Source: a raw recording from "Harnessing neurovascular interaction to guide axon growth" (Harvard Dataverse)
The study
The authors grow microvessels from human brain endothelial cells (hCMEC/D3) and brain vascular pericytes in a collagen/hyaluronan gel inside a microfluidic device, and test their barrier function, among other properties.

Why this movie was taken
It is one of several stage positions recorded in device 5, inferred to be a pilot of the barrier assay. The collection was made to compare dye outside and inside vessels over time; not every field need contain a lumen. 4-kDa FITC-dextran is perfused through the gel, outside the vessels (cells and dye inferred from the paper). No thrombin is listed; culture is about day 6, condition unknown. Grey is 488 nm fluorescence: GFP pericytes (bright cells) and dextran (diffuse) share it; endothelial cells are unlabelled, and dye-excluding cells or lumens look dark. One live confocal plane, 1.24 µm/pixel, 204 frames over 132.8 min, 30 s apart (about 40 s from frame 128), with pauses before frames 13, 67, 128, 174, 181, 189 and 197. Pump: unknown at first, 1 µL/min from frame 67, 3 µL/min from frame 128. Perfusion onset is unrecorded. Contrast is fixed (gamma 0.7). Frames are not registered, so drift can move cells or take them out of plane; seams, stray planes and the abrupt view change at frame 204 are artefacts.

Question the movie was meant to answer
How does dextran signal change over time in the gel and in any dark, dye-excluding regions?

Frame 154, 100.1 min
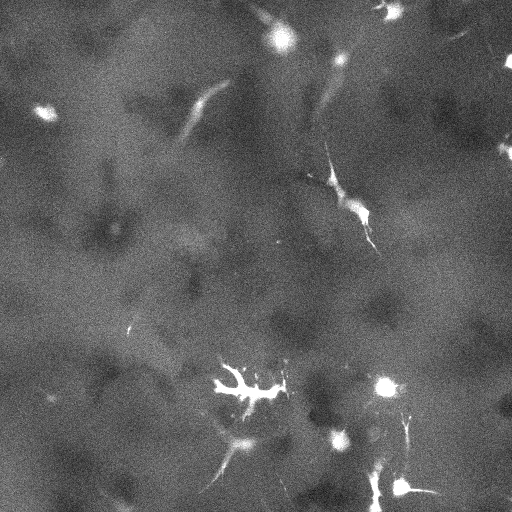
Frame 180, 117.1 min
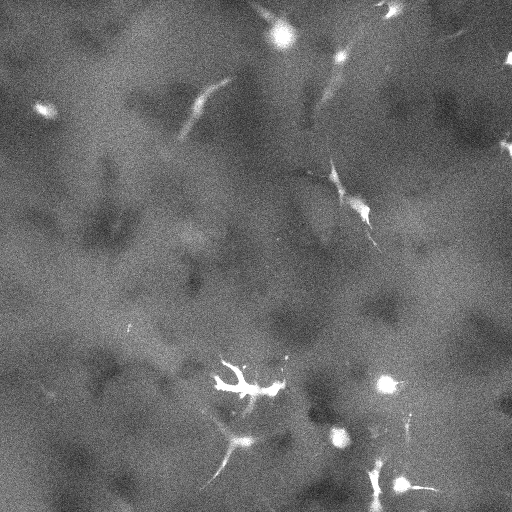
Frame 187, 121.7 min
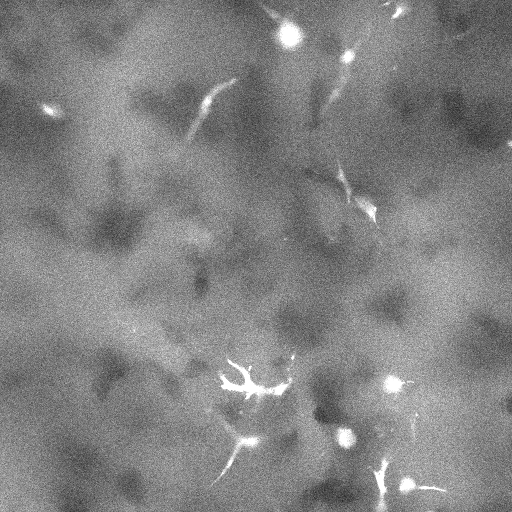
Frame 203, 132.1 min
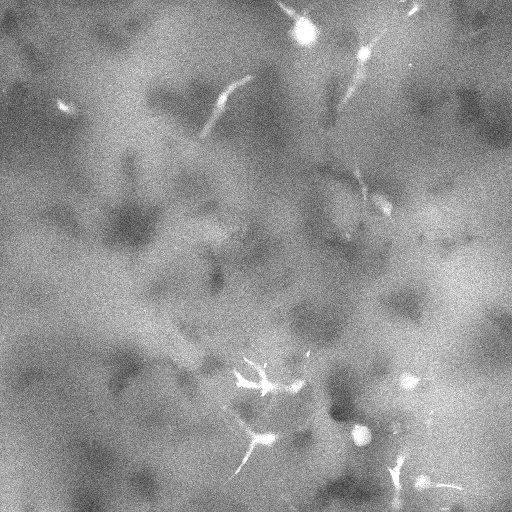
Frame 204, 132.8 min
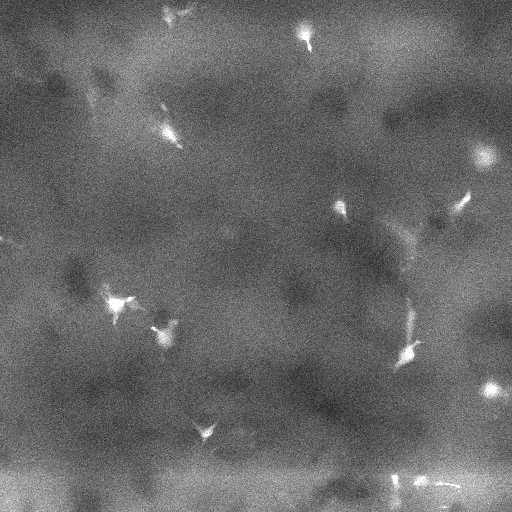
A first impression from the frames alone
Dextran surges after almost two hours of slow loading, then levels off. The gel loads slowly through frame 180, is clearly brighter by frame 186, brighter again by frame 192, and then nearly flat to frame 203. Diffusion from a steady source should slow with time, not accelerate. The bright GFP pericyte bodies do not brighten in step, and the notes report later onsets in other fields, so a common laser or detector change is unlikely. Inference: a second pulse of dye reached this gel, or a blocked or bypassed flow path opened. A gel crack, a freed bubble or late delivery of the 3 µL/min step are all possible. Slow focus drift may add to the rise.

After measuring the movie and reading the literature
Late dye wave sweeps through the gel
After almost two hours of slow loading, a wave of dye crossed all four imaged fields of one device from the same side within about 15 minutes, probably because fluid began to flow past or through the gel, though the route and the trigger are untested.

What happened. Field 03 brightened slowly until about 117 min, then about eleven times faster for five minutes, and levelled off near 125 min. The reader's observation holds, and the surge appears in 4 of 4 fields opened from this device, which is one event in one device. It is not an instrument change: noise per unit signal was constant, GFP features did not brighten, and fields rose at different times. Earlier jolts of similar size produced no surge.

What is seen. Half-rise times run left to right in 4 of 4 fields, with medians from 119.7 to 127.4 min. Earlier, in the three fields recorded from the start, field 03 was richer in dye on its left and fields 06 and 09 on their right. As the front came, the right edge of field 06 dimmed by up to 11% in 6 of 8 row blocks; no such fall occurred in the other three fields.

What speaks against simple flow. At 118.5-121.5 min an in-plane flow fit gives 4.25 um/s in field 03 but about zero in fields 06 and 09, and an out-of-plane dye supply explains field 03 about as well. The idealised model predicts a deeper dip than seen. From about 120-122 min flow of 2.6-3.8 um/s is fitted in fields 06, 09 and 18. I therefore lower flow onset with some passage through the gel to about 60%, and raise a bypass or gap filling with dye to about 25%. The reader's narrower inference, a new pulse or an opened path, is partly supported: an opened path is favoured, a pulse alone is not. The trigger is untested; changes follow recording breaks at 110-112 and 116 min, with a common sideways shift.

Could processing have made it? Undoing gamma, taking column medians and registering frames cannot make a rise visible in raw frames, and the dip survives without registration. But one plane cannot exclude dye from above or below. Dropping seam and stray-plane frames thins fields 06 and 09 around 116-119 and 125-130 min. Dividing by the final plateau assumes uniform final dye; field 06 saturates in up to 6% of its area, so its late speed and plateau are least secure. Shadow bands distort field 18.

Meaning. This is device transport, not cell behaviour. The passages of the paper read report no such event, and these are inferred pilots, so published values are not questioned. Flow-set dye profiles in collagen chips are known (PMC7617951). The comparison movie, without a surge, lasts only 10 min. A pump log, stage map and z-stack would decide.

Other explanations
1) Bypass channel, crack, or dye-filled gap above or below the plane, as the main route (about 25%, raised from 10%). For: out-of-plane supply fits f03 about as well as flow; all fields shift nearly rigidly toward +x, as gel slip would. Against: f06's falling right edge; in f09 and f18 at 120-126 min and f06 at 124-127, flow fits better than exchange alone (e.g. f09 0.0056 against 0.0119). At late times the two are nearly equal (128-132 min in f18, f09, f06).
2) A second, stronger dye pulse with flow unchanged (about 10% as sole cause). Against: reversed gradients, f06 dip. A stronger source arriving together with flow is not excluded; plateau normalisation cannot tell.
3) Laser, detector or display change (under 1%): staggered onset, constant noise gain, GFP not rising.
4) Focus or stage drift (about 2%): earlier jolts gave no surge; could add to local changes.
5) Diffusion from a steady source (under 1%): v=0, no supply, fits f03 badly (0.0857 against 0.0049); but at 118.5-121.5 min it fits f06 and f09 as well as pure flow does.
6) Cell-driven change (under 2%): no such change was measured.

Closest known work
Nearest opened: PMC7617951 (passages), collagen gel chip with controlled advective-diffusive gradients at Peclet -10 to +10, D about 130 um2/s for CCL19. Same: gel transport is set by small pressure differences between side channels. Differs: steady controlled flow, no delayed switch.
PMC8969162 (opened, passages): dye movement through mouse aortic wall fitted by 1-D advection-diffusion (0.23-0.40 um/s). Same: velocity from a dye kymograph. Differs: imposed pressure in tissue.
PMC6379421 (source, opened): same assay, no such event in the passages read.
PMC7281095, PMC10673418 (abstracts only): air or device compliance delays flow in syringe-pump systems.
Left as new: only that one pumped, cell-laden gel loaded slowly for about 117 min and then received a one-directional front; no new principle.

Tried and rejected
Instrument change (noise gain, GFP contrast): negative. Quadrant strain: shifts uniform within about 2.3 px, no clear strain; gel slip cannot be separated from stage or device motion. First synthetic velocity control failed at 3 and 6 um/s because the front had left the window; redesigned and passed. Whole-window flow fits hid an adverse result: at 116.6-121.3 min f09 and f06 gave only -0.02 and 0.21 and f18 0.30 um/s against 3.58 in f03; shorter windows and an out-of-plane supply model were then run. Some short-window fits are meaningless when the profile is flat (f03 -7.7 um/s at 124-127 min) or hit a bound (f09 flow-plus-supply 12.0). A right-edge dip was looked for in all four fields, found in one. The idealised two-sided model predicts an f06-like dip but a deeper, faster one than seen (0.536 to 0.386 in 2 min at 3 um/s). Absolute-threshold arrival is affected by shading; gradients rechecked after normalisation. Selective filling of dark regions not resolved: dark and bright gel scaled together in f03.

